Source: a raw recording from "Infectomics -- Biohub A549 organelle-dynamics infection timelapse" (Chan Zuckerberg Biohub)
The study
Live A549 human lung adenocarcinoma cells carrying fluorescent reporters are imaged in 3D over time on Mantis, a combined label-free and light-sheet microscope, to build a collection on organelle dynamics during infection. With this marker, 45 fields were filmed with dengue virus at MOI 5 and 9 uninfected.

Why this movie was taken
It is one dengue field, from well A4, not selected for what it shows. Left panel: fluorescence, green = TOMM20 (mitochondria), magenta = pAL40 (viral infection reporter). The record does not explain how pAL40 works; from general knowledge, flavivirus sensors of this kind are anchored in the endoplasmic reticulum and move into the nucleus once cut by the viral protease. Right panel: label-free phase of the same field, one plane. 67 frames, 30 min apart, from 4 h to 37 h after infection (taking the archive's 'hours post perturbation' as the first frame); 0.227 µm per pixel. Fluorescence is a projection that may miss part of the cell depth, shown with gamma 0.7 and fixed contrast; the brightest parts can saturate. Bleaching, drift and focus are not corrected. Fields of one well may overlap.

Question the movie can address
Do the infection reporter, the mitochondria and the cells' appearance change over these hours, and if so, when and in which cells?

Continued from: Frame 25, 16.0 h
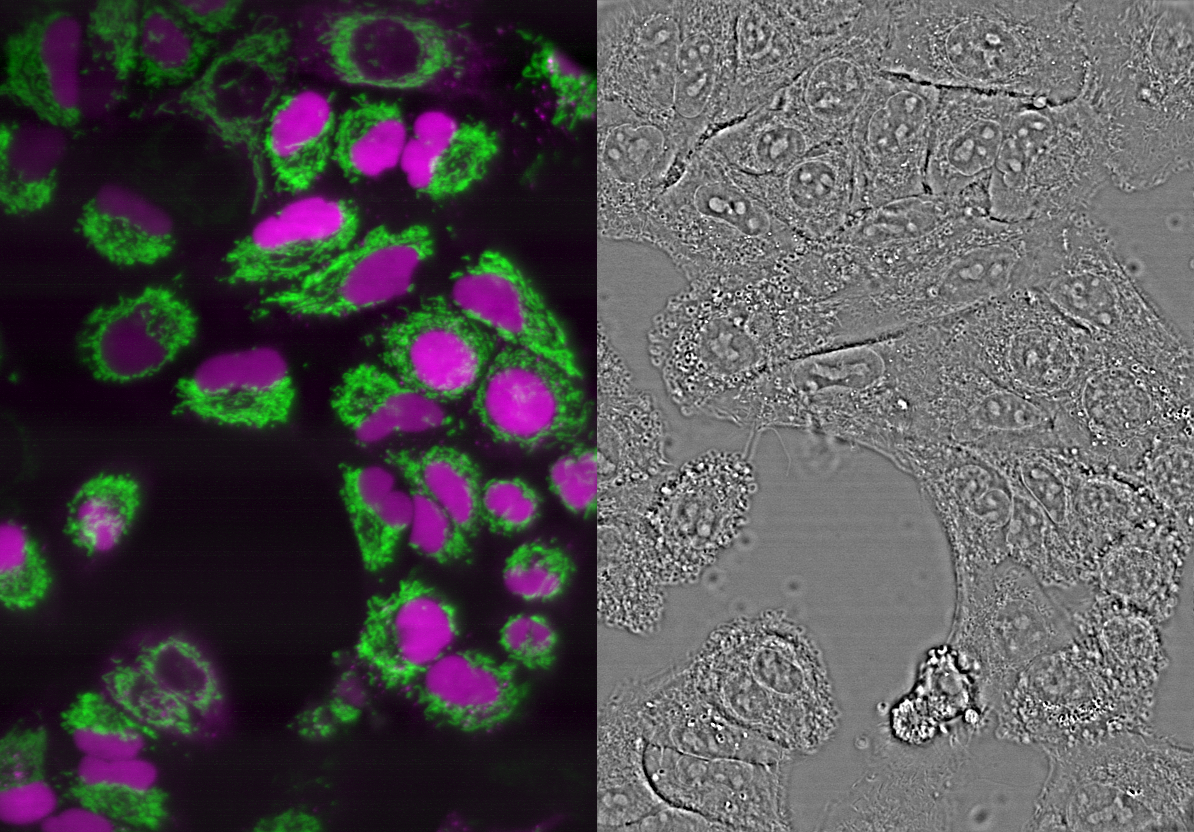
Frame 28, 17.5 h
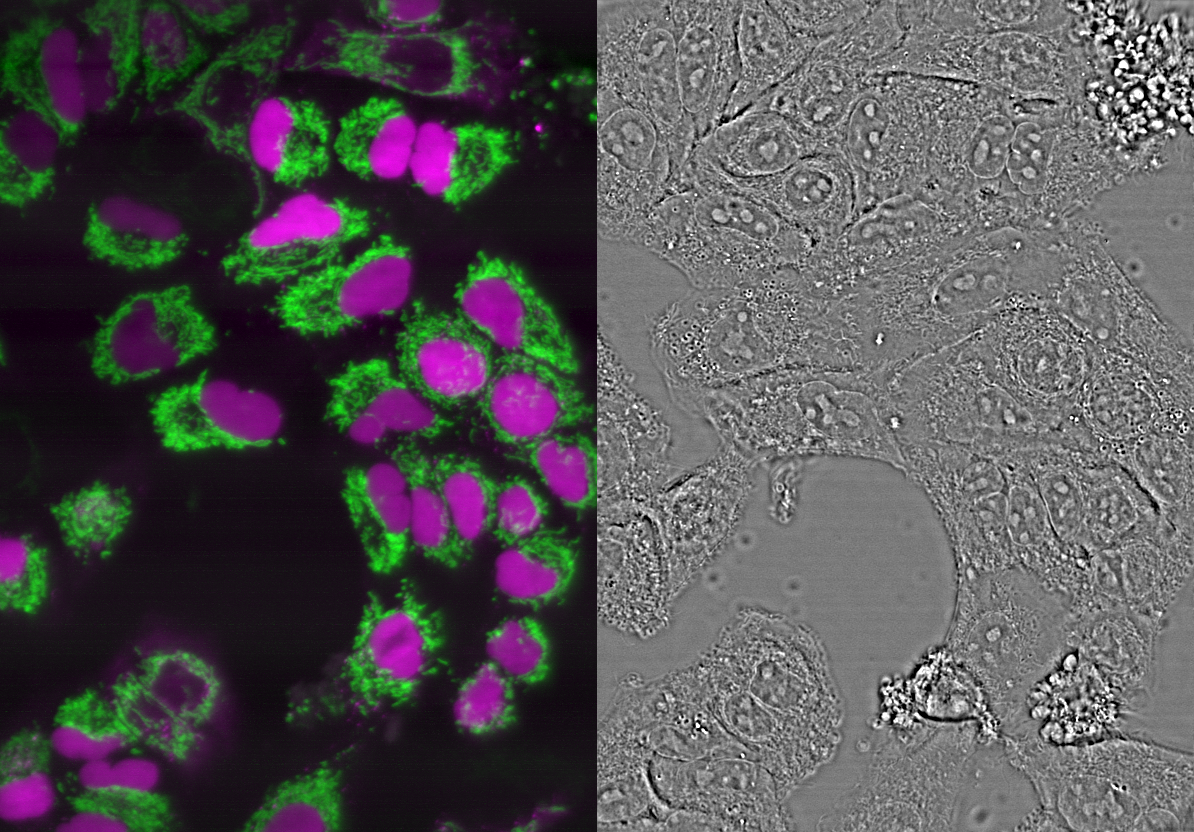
Cell death is spreading, with two more cells collapsing, and nuclear reporter level does not clearly predict which. At the upper-right edge, a cell still spread at 16.5 h is blebbing violently by 17.0 h, with its mitochondria broken into puncta. By 17.5 h it is a heap of blebs with little TOMM20 left in view, and no strong nuclear reporter was evident beforehand. A strongly nuclear cell in the lower island contracts and blebs between 17.0 and 17.5 h, but its shrunken nucleus still holds pAL40, so its envelope is probably intact. Both resemble the first death, whose remnant is now almost signal-free. Apoptosis is likely; dengue can trigger it in other systems, but stress or light damage is possible.

The isolated left-edge cell abruptly loses distinct nuclear reporter at 17.5 h, but it has only drawn up into a narrower, smooth-surfaced shape, as at 10.5–11.5 h, without rounding. Most of its reporter has left view instead of spreading into its cytoplasm, so its nucleus has probably been lifted out of the imaged depth; mitosis or leakage is less likely. The recent daughters reflatten, and most survivors keep networked mitochondria, so no shared fragmentation precedes death.

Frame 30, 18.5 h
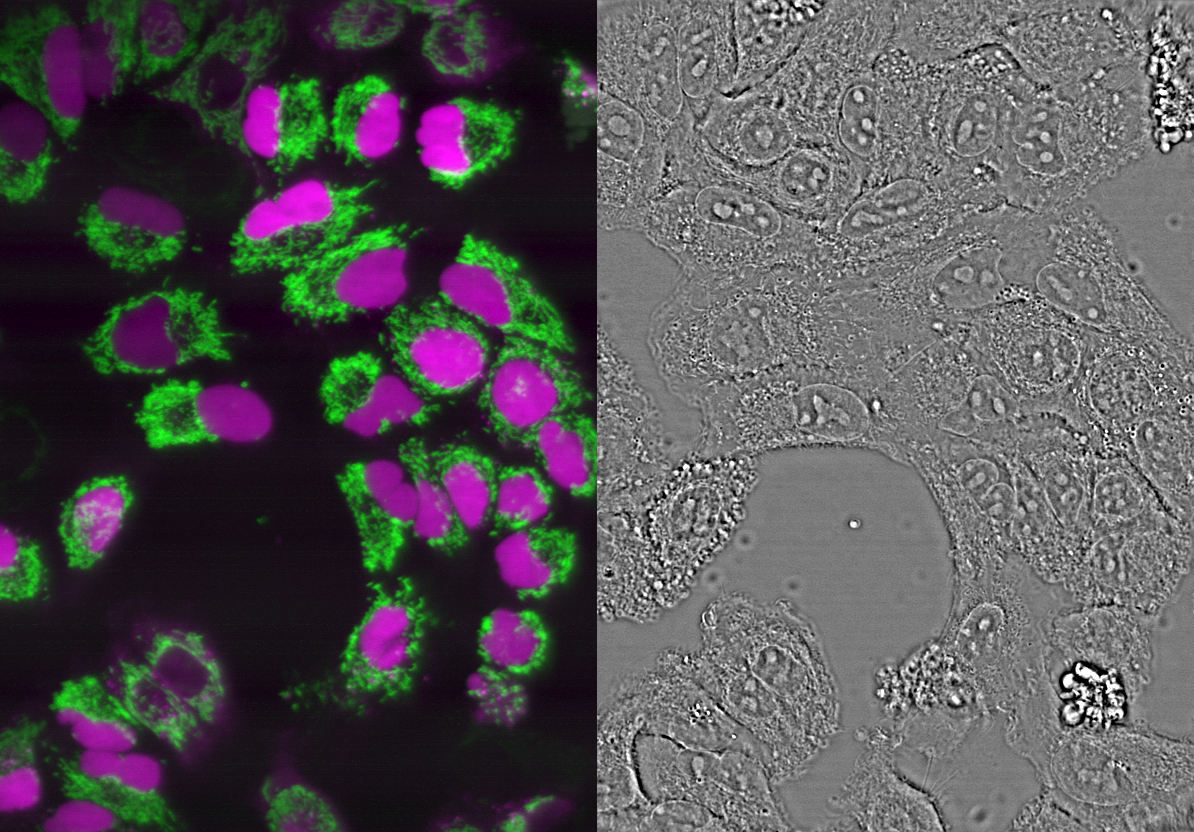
The strongly nuclear cell that began blebbing in the lower island is now dismantling itself. By 18.0 h its reporter-filled nucleus has become a few separate rounded lumps. By 18.5 h little more than weak, speckled pAL40 and scattered TOMM20 remain, over a cluster of refractile bodies. Nuclear fragmentation within an hour of collapse makes apoptosis the best reading, though its trigger remains unknown.

The isolated left-edge cell did not divide. It respreads by 18.5 h with the densely granular surface it had from 12 to 17 h, and its nuclear reporter returns to the 17.0 h level. A signal that vanishes and comes back whole within an hour was not lost from the nucleus; the cell is repeatedly pulling up and respreading, which shifts its nucleus in and out of the imaged depth.

Mitosis continues: a weak-reporter cell at the top edge goes from spread to round at 18.0 h and is two separated cells with mitochondrial networks by 18.5 h. A lower-edge cell also rounds at 18.0 h and disperses its nuclear reporter, probably in mitosis. The other strong expressers keep steady nuclear signal and networked mitochondria.

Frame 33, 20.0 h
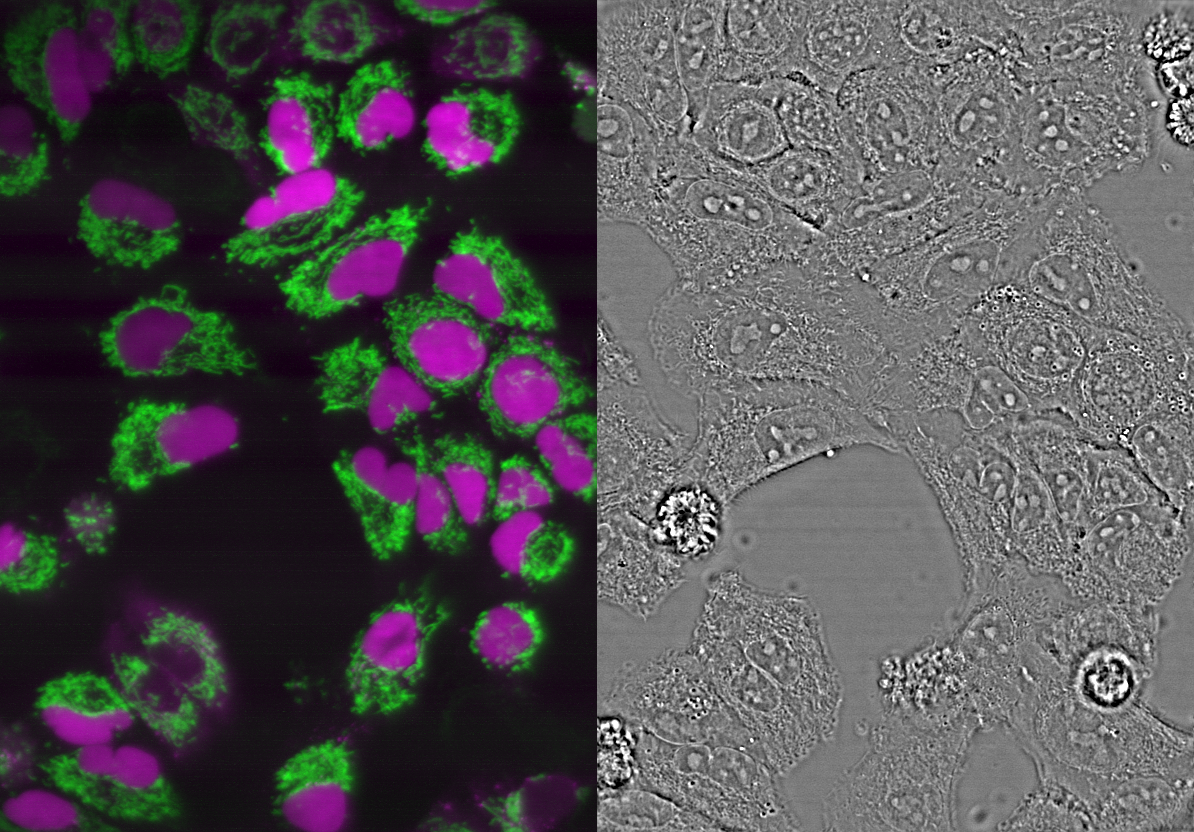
Two more cells are lost, while their neighbours keep dividing. The isolated left-edge cell draws up once more at 19.0 h, its nuclear reporter again fading from view, but this time it does not respread: by 19.5 h it is a ball of blebs with only scattered TOMM20 puncta. The collapse itself therefore takes half an hour or less, like the earlier deaths. Its earlier cycles of pulling up may have been distress or ordinary edge movement. At the lower-left edge, a cell still strongly nuclear at 19.0 h is blebbed by 19.5 h, with only faint speckled pAL40. The lower-island remnant becomes a signal-poor sphere, perhaps late membrane failure.

A weak-reporter cell near the top rounds at 19.0 h with dispersed mitochondria and is two daughters by 19.5 h. The lower-edge cell regains nuclear reporter by 19.0 h, supporting mitosis, although I cannot identify a sister.

Most surviving strong expressers hold both nuclear signal and mitochondrial networks, so a plateau in pAL40 is not itself a sign of imminent death. Infection remains an unproven cause.

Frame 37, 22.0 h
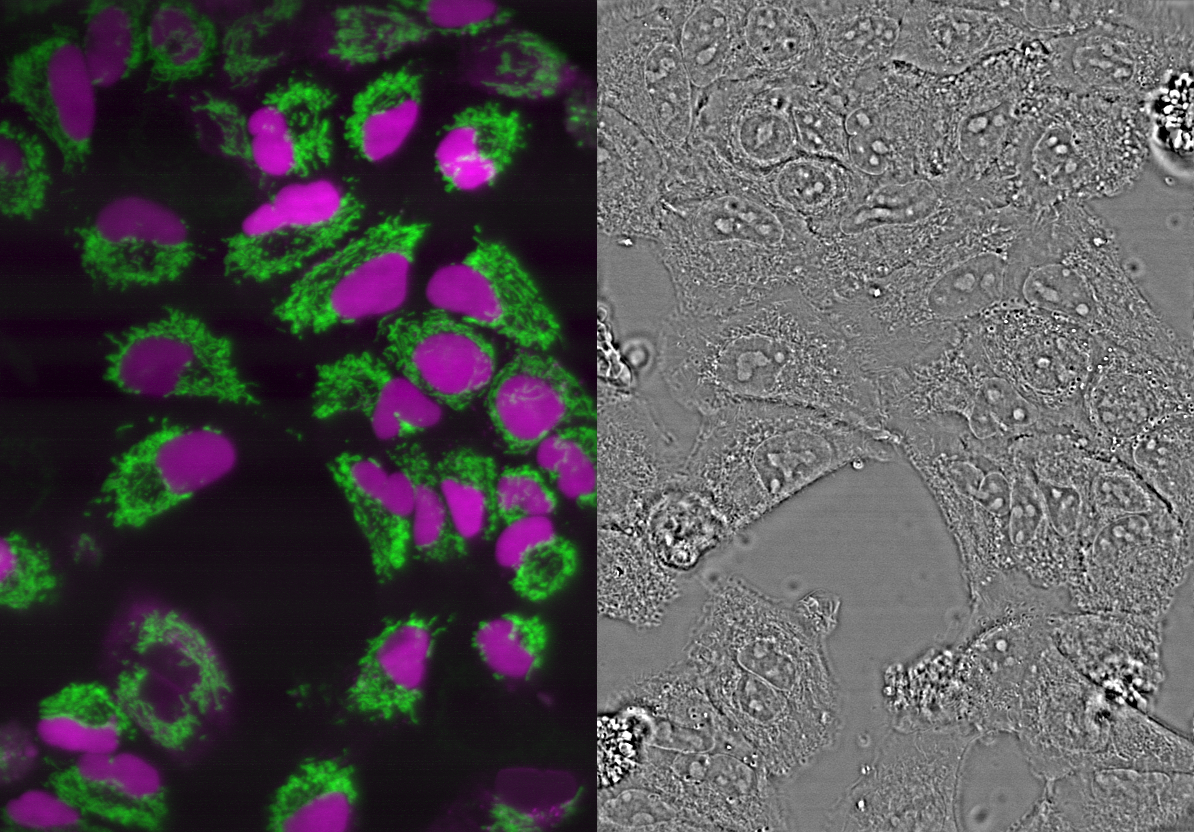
The survivors are holding a plateau while the earlier dead cells break down, and I see no cell round up or divide over these two hours. After repeated divisions before, this could mean cycling has slowed, but so few cells and so short a time cannot separate that from chance.

The isolated left-edge cell loses its last TOMM20 puncta by about 20.5 h, and its ball of blebs then slumps into a flatter, low-contrast remnant. The lower-island sphere turns granular by 21.0 h and is scattered debris by 22.0 h. With no phagocyte visibly engulfing them, both fit late membrane failure (secondary necrosis).

Strong expressers keep high nuclear pAL40 with no clear further rise, perhaps because little releasable reporter remains. Their mitochondria stay networked, sliding over and into clefts of lobed nuclei that change shape between frames. By contrast, two overlapping cells at lower left, whose mitochondria together look like a ring around two nuclei, still have faint cytoplasmic reporter without nuclear enrichment, so the response is not uniform; low infection or low expression could explain it.

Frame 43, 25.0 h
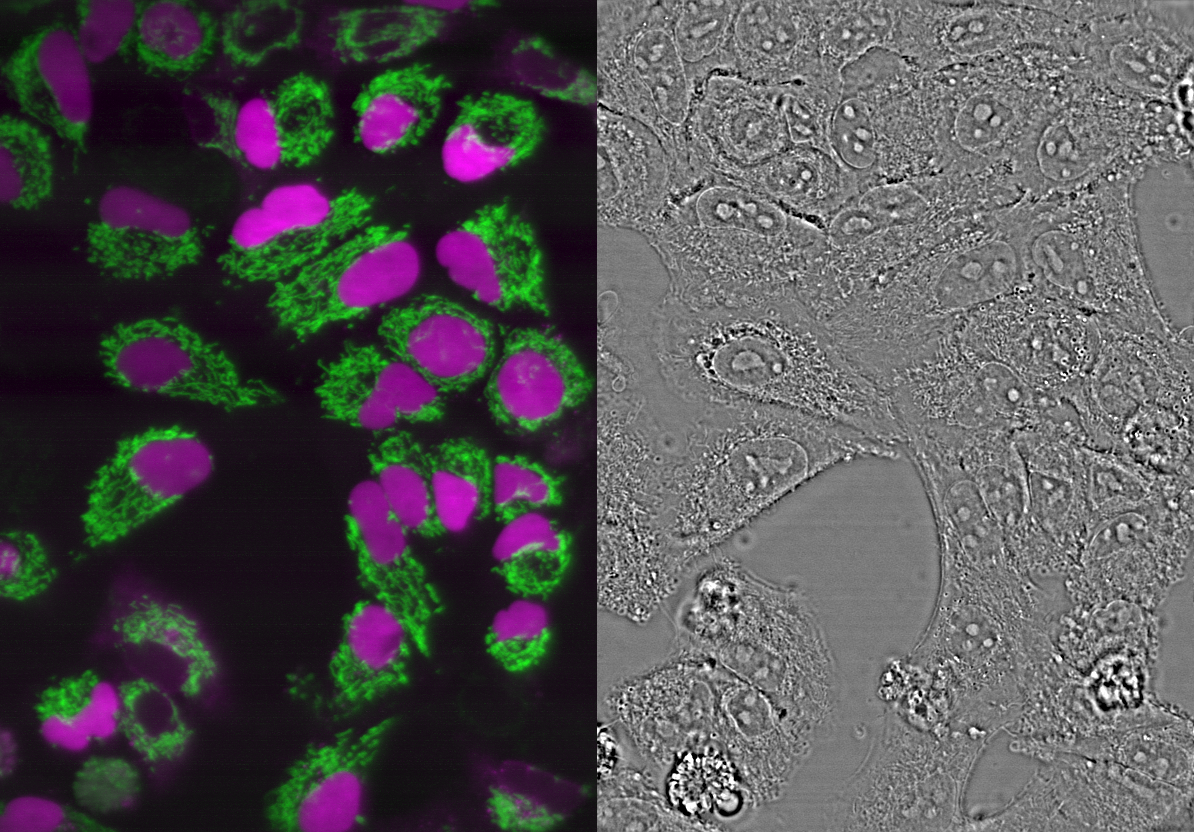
Division continues in at least one cell while two others with nuclear reporter die. At lower right, a cell with almost no TOMM20 or pAL40 signal, so seen mainly in phase, is spread at 22.0 h, round with retraction fibres at 22.5–23.0 h, a pair at 23.5 h and respreading daughters from 24.0 h. The preceding quiet was therefore not a general arrest, although this cell cannot report its infection state.

At lower left, a strongly nuclear cell with a mitochondrial network at 23.5 h is a cluster of blebs by 24.0 h. Its nuclear pAL40 has gone, and only a diffuse, weak TOMM20 glow without threads follows. At the right edge, another keeps its nuclear signal and mitochondria until 24.0 h, then loses nearly all signal by 24.5–25.0 h as its surface blebs. Such abrupt loss probably means membrane failure late in apoptosis, although lifting out of the imaged depth could contribute. Infection remains an unproven trigger.

The two weak-reporter cells that overlapped at lower left begin to part, their shared ring of mitochondria resolving into a crescent beside one nucleus and a ring around the other. Surviving strong expressers hold their nuclear plateau and filamentous mitochondria, so death remains scattered and there is still no general fragmentation.

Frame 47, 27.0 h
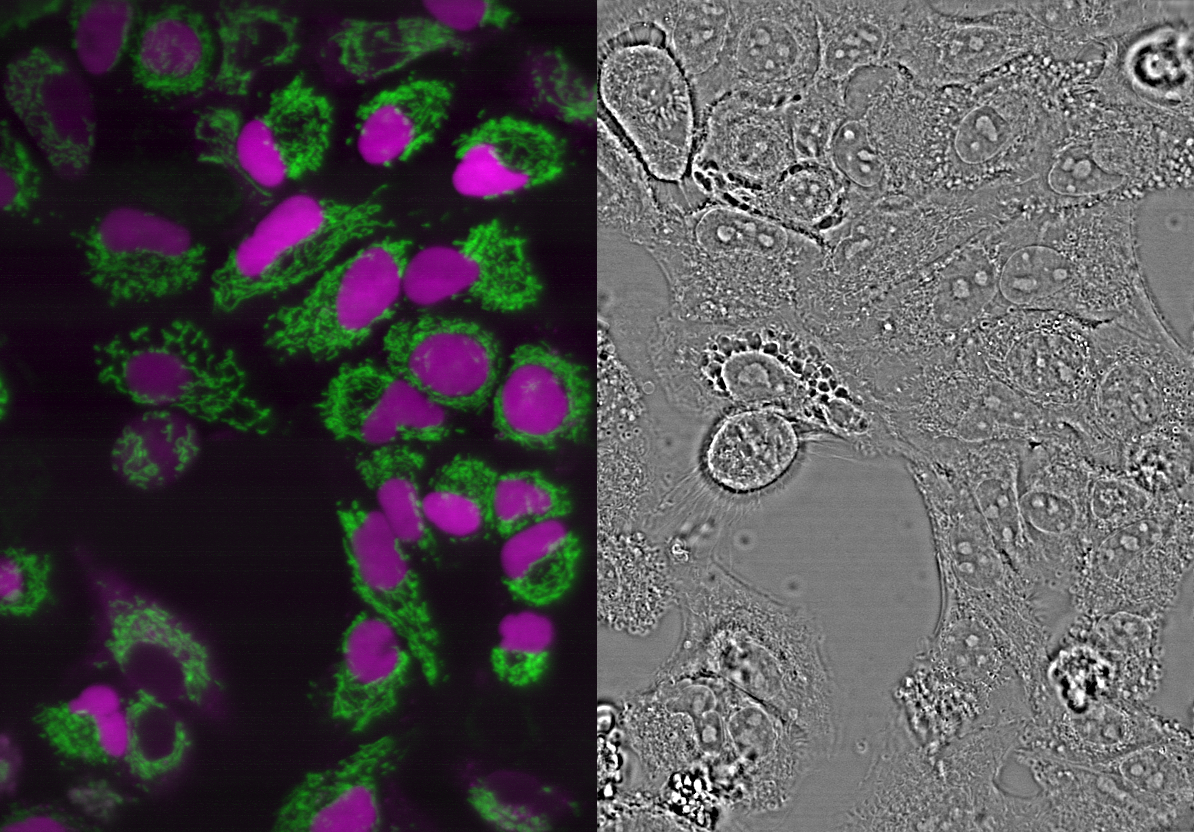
Reporter-positive cells are probably entering mitosis again, the first such case since about 20 h, so a filled nucleus is still no lasting block to cycling. The strongly nuclear cell beside the open gap stays spread through 26.5 h, then rounds by 27.0 h with retraction fibres, dispersed pAL40 and threadlike mitochondria scattered through the cell. The cell at the upper left contracts in the same half hour, loses its nuclear reporter and dims in TOMM20. Its smooth outline and retraction fibres favour mitotic entry there too, but nuclear leakage in a dying cell is not excluded until it divides or blebs.

The cell just above the gap shows a different change. Its perinuclear granules enlarge steadily from 25.0 h into large vacuoles, and its mitochondria thin out into separated, curved threads, probably pushed apart by them. Its nucleus stays smooth and keeps its reporter, so this is not the abrupt blebbing death seen before. Swollen ER or endosomes could produce it. Zika, a related flavivirus, causes extensive ER-derived vacuoles in other cells (PMC6971992), but stress could too. Other survivors hold their nuclear plateau and mitochondrial networks.

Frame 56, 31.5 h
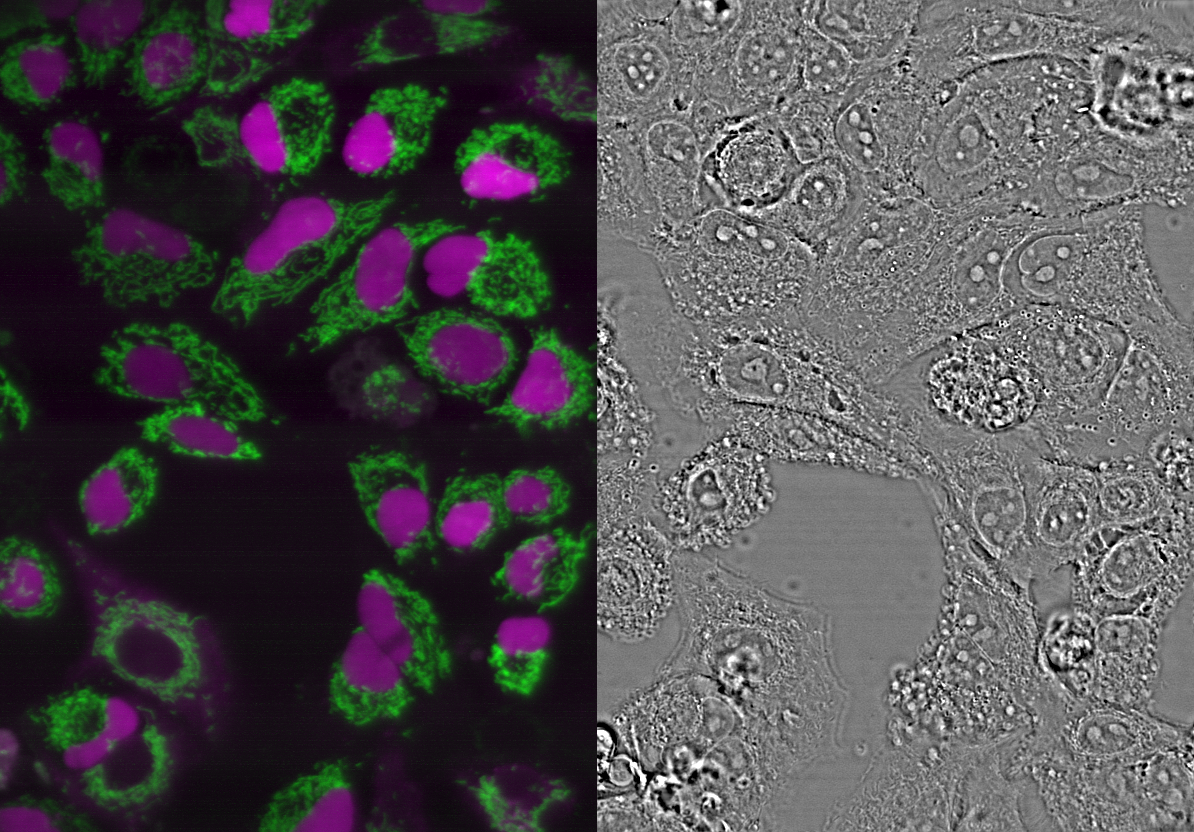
Mitosis completes and vacuolation proves reversible in one cell, while one more cell dies. The round cell beside the gap is two daughters by 28.0 h, and both nuclei regain strong pAL40 by 28.5 h, probably by re-import. The contracted upper-left cell is a blebby pair at 27.5 h and two spreading cells with nuclear reporter by 28.0 h, so it too was dividing, not leaking. The two weak-reporter cells at lower left are now clearly separate, each with a mitochondrial network around an unenriched nucleus.

The vacuolated cell recovers: its vacuoles dwindle until few remain at 31.5 h, and its separated mitochondria close into a denser network. Clear spaces meanwhile open around the nucleus of a reporter-positive cell at the right and, at 31.5 h, around a nearly unlabelled cell near the top. Similar large vacuoles appear at late hours in other dengue fields but not in the uninfected fields examined, so infection probably promotes them, although this recovery shows they are not always a step toward death.

In mid-island, a cell with a lobed, reporter-filled nucleus still has organised mitochondria at 30.0 h. By 31.0 h it is blebbed, with clumped mitochondria and a shrunken nuclear signal; by 31.5 h only faint, diffuse pAL40 remains, suggesting that its nuclear envelope has leaked during probable apoptosis. Most other survivors keep their plateau and networks.

